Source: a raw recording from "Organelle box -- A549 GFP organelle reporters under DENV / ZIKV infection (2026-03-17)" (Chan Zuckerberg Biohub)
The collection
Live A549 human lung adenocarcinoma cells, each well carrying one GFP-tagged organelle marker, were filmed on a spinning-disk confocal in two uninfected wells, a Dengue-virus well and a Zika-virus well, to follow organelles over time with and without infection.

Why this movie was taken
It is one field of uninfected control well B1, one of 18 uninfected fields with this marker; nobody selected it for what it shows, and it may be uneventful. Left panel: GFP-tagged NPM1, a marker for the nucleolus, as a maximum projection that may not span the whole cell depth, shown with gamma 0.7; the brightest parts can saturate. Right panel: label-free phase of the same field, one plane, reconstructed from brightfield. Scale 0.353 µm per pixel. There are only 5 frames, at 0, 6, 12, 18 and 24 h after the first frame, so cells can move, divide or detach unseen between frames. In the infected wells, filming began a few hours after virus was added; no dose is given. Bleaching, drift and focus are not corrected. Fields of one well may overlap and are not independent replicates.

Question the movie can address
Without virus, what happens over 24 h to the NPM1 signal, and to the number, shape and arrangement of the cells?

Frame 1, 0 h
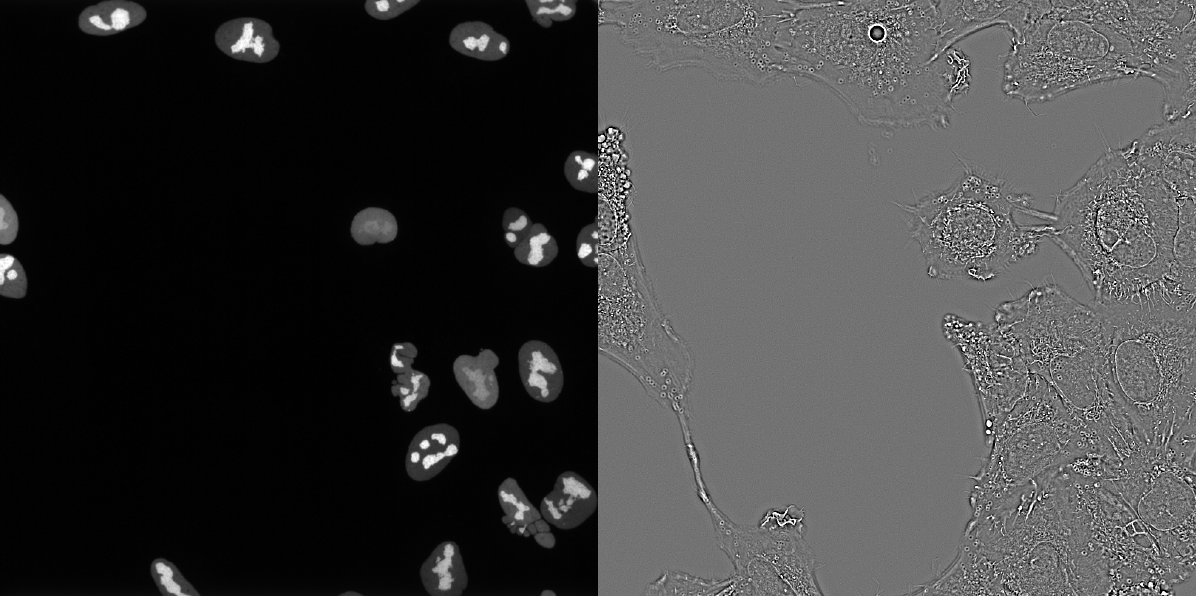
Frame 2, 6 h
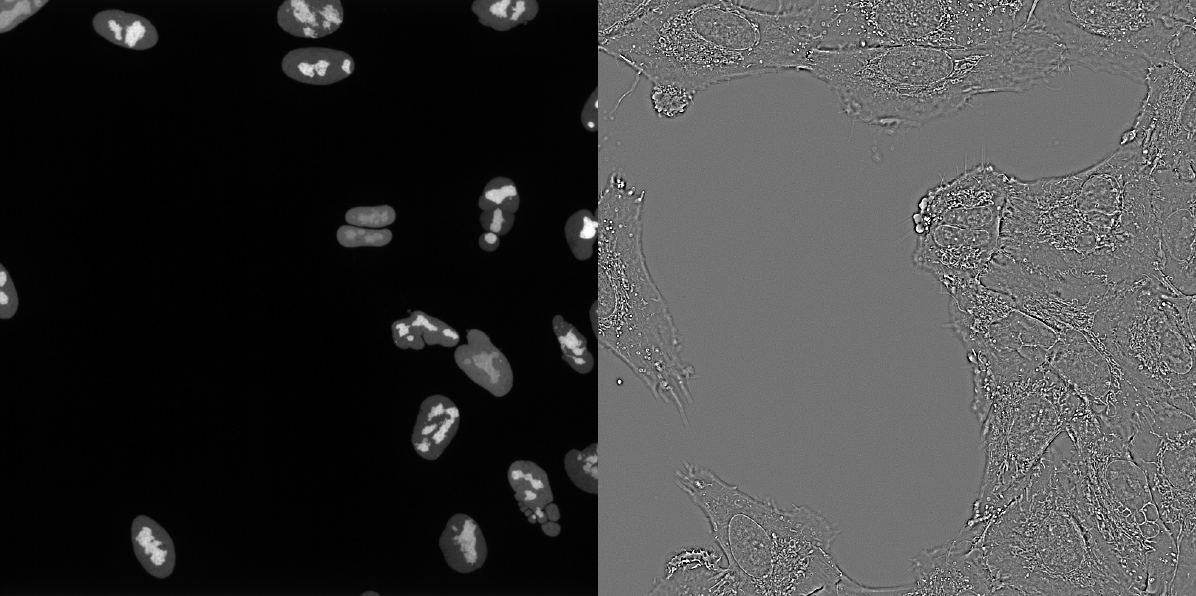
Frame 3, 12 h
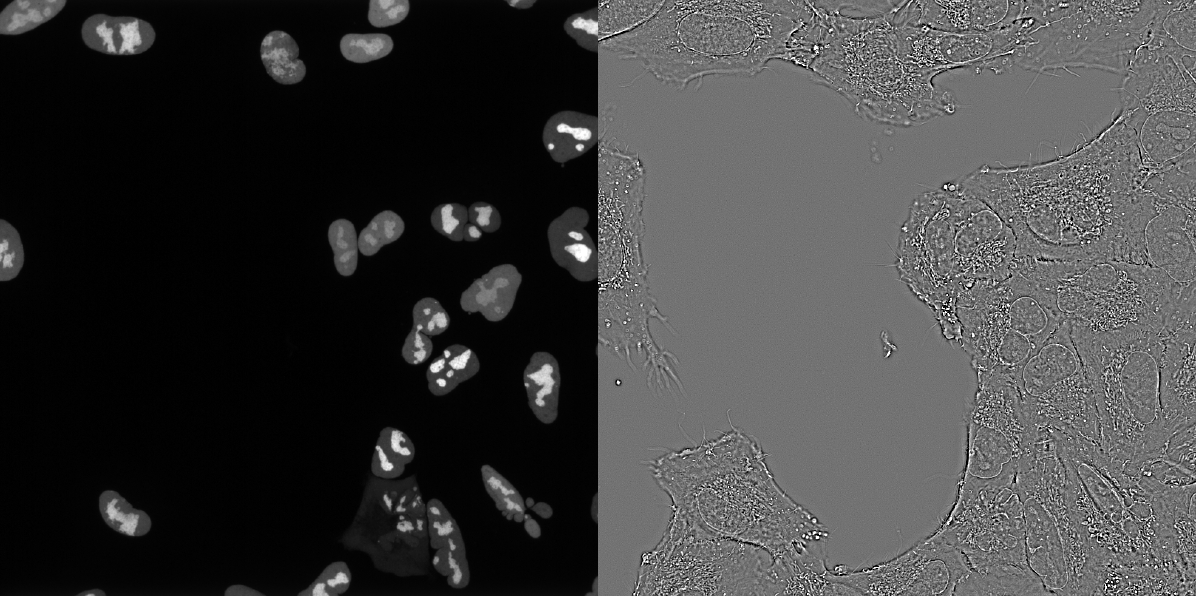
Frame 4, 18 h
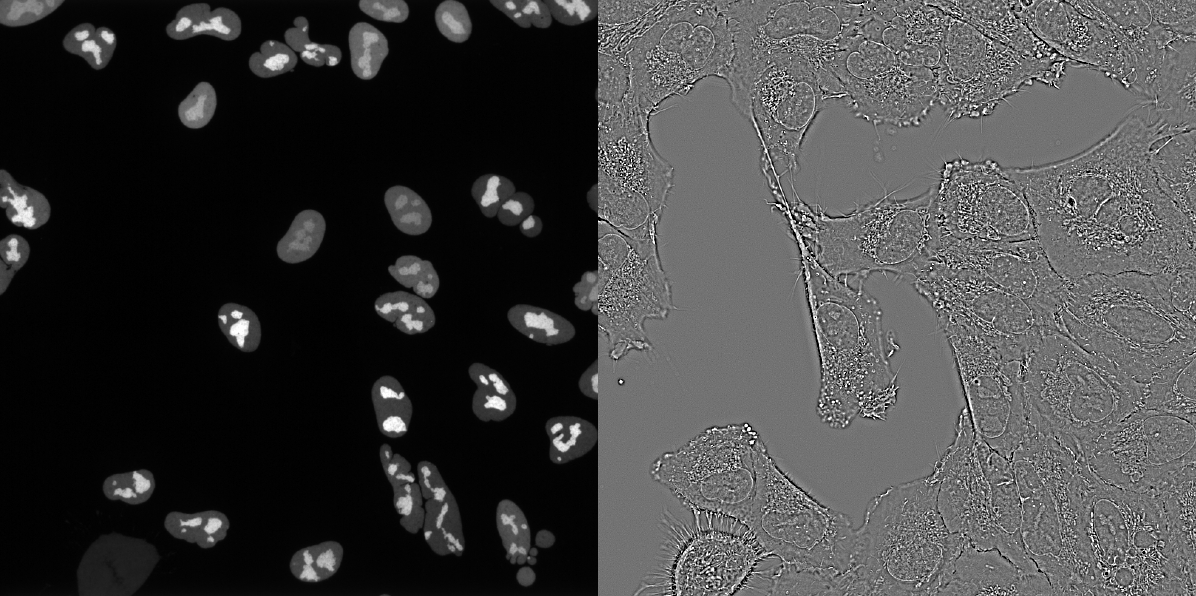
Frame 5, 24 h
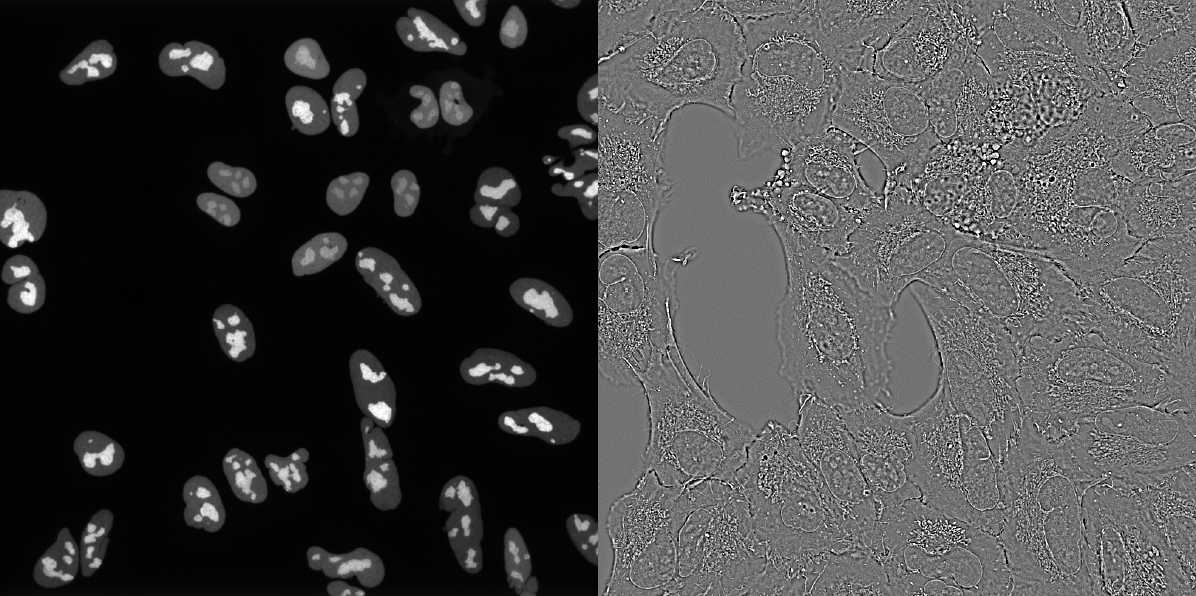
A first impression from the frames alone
A low-retention NPM1 state appears to be inherited by cells that keep dividing. Seen: some nuclei hold high nucleoplasmic NPM1 and weakly contrasted nucleoli. One such nucleus at 0 h is replaced by a matched pair at 6 h. Two pairs of smaller nuclei lie near those positions at 24 h, all with the same pattern, and similar nuclei sit together near the upper edge. Known: NPM1 leaves nucleoli when rRNA synthesis is disturbed, and A549 cells carry wild-type p53, so strong nucleolar stress would be expected to slow or arrest the cycle. Inference: apparent division twice within 24 h argues against severe stress. It favours a stable clonal difference, such as a tagged NPM1 with impaired oligomerisation or RNA binding, different competition from untagged NPM1, or a heritable low rRNA output.

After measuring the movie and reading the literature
Dim-nucleolus NPM1 pattern probably runs in families
In uninfected lung cancer cells, about one nucleus in five (73 of 351 nucleus views) holds GFP-tagged NPM1 only weakly in its nucleoli, and one isolated cell of this kind gives a matching pair and then probably up to four matching descendants in a day, which a mixed reporter line would explain but which was not proved.

Cause and exact parentage could not be tested: frames are six hours apart and there is no genotype, endogenous stain or second nucleolar marker.

NPM1 normally concentrates in nucleoli. In the four uninfected fields opened, 73 of 351 nucleus-views hold it only weakly there. The nucleolar/nucleoplasmic ratio has two modes, near 1.7 and 4.0, with few values between, and a contrast measure without thresholding agrees. Low and high cells adjoin in one frame, so focus, bleaching or display cannot easily create the classes. Maximum projection can lower contrast in rounded cells, including the focus cell at 0 h.

One isolated low cell supports inheritance. Its ratio is 1.37 at 0 h; a half-size pair reads 1.44 and 1.46 at 6 h; the two grow into separate cells by 18 h (1.62, 1.51). At 24 h two smaller pairs read 1.51 to 1.58. One pair lies close to its supposed parent. The other is contested, because an undivided low nucleus lies nearer to that parent. Two of four descendants are therefore probable and two are possible.

Wider evidence agrees, with limits. Of 25 sister-like pairs, 22 match and 3 differ. Counting one frame per movie, low nuclei neighbour each other more than chance at 12 h (13 of 22 vs 4.6) and 24 h (11 of 29 vs 5.2), but not significantly at 0 h (4 of 14 vs 1.5). Linked nuclei stayed low in 17 of 30 cases vs 3.8 expected, yet some of those links are doubtful too. Of 18 apparent switches, 6 are mitotic stages, 8 look like wrong partners and 4 remain open.

All five other movies have low nuclei, from 1.7% to 24% of views. The lowest is another field of the main movie's own well, so the class is patchy, as clones would be.

Parts of the original account fall away. Two upper-edge examples are mitotic or post-mitotic, and the budded nucleus is secure only to 12 h.

The best explanation is a mixed reporter line with differing tagged NPM1 or tagged/untagged balance (about 60%). Edited pools contain diverse alleles (PMC11037917), and localisation of NPM1 variants depends on untagged NPM1 (PMC5383266). The record does not say how the line was made. Inherited physiology (15%) and mild stress (8%; PMC5133708) remain. Cloning both classes, sequencing the tag junction and staining endogenous NPM1 would decide.

For users of this dataset: judge NPM1 redistribution after infection against this uneven minority, present without virus.

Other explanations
1. Cell-cycle stage. True for some low nuclei: 6 of 18 viewed switches are mitotic-stage. Cannot explain a smooth, low-contrast lineage over five time points. As whole story: 7%.

2. Inherited physiological or epigenetic state (low rRNA output, NPM1 modification), tag normal. Not excluded; nothing here separates it from a tag difference. 15%.

3. Nucleolar stress. NPM1 leaves nucleoli under stress (PMC5133708). Probable cycling, visible nucleoli and two classes argue against severe stress; mild stress shared by neighbours would also cluster. p53 and rRNA synthesis not measured. 8%.

4. Local environment shared by neighbours rather than descent. Clustering and sister-like pairs cannot separate these. Against: low and high cells adjoin in the same frame, and the focus cell was isolated at 0 h. Included in 2 and 3.

5. Reversible switching. Open cases: three successive links in uninfected1_7 near (150,60), which would read low-high-low-high from 6 to 24 h if one cell, though shapes suggest different cells; and one in uninfected2_0 at (575,163), 1.48 to 3.25 from 0 to 6 h. 4 of 18.

6. Misassigned lineage. About 35% that at least one 24 h pair has another parent; the class remains. A binucleate cell is unlikely given separate bodies at 18 h.

7. Image processing. A maximum projection can mix nucleolar and overlying nucleoplasmic light and lower contrast, especially in thick rounded cells such as the focus cell at 0 h. It is unlikely to make spread low cells beside high ones, under one fixed display. Clipping affects bright nucleoli only and understates the gap. Six-hour sampling, not averaging, is the main threat to the lineage. As whole story: 5%.

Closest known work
Nearest opened: PMC11037917 (passages). Split-mNeonGreen tagging in iPSCs; clones had correct, mutated and indel alleles, and clonal lines are recommended because pools hide such edits. Same: a basis for discrete heritable differences in a tagged line. Differs: other cells and no NPM1 passage found; whether this A549 line was made so is unknown. Left as new: a two-class NPM1 distribution with a probable inherited lineage in this A549 dataset.

PMC5383266 (opened, passages): localisation of fluorescent NPM1 mutants depends on untagged NPM1 and hetero-oligomers. Same: sequence and partner level matter. Differs: leukaemia mutants that go cytoplasmic, transfected lines.

PMC5133708 (opened, passages): stress moves NPM1 to the nucleoplasm. Same direction; differs in being acute and induced.

PMC5838202 (opened, passages): nucleolar and nucleoplasmic NPM1 oligomer pools. Bulk biochemistry, no cell classes.

PMC11098740 (opened, passages): pooled tagged clones; compounds change NPM1 localisation. No heritable NPM1 class in the passages read.

PMC13663732, PMC4786410 (not opened; abstracts): oligomerisation, phosphorylation and multivalent binding set NPM1 entry to nucleoli.

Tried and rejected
Cell-cycle stage as sole cause: rejected for the focus lineage, kept for 6 of 18 switches. Binucleate cell: unlikely from phase at 18 h. Upper-edge pair and mottled nucleus as evidence: dropped. Equal bright-area fraction as proof of normal nucleoli: weakened, because Otsu splitting favours equality. Cytoplasmic GFP leak: ring 3.27 vs 3.20 grey levels, p=0.03, too small to interpret. Phase texture inside nuclei 31.8 vs 25.9, p=4e-14 (repeated cells), unexplained; may reflect rounding. Two searches (B23.2 isoform, A549 subclones) returned nothing because the allowance was used up, so the literature check is incomplete.

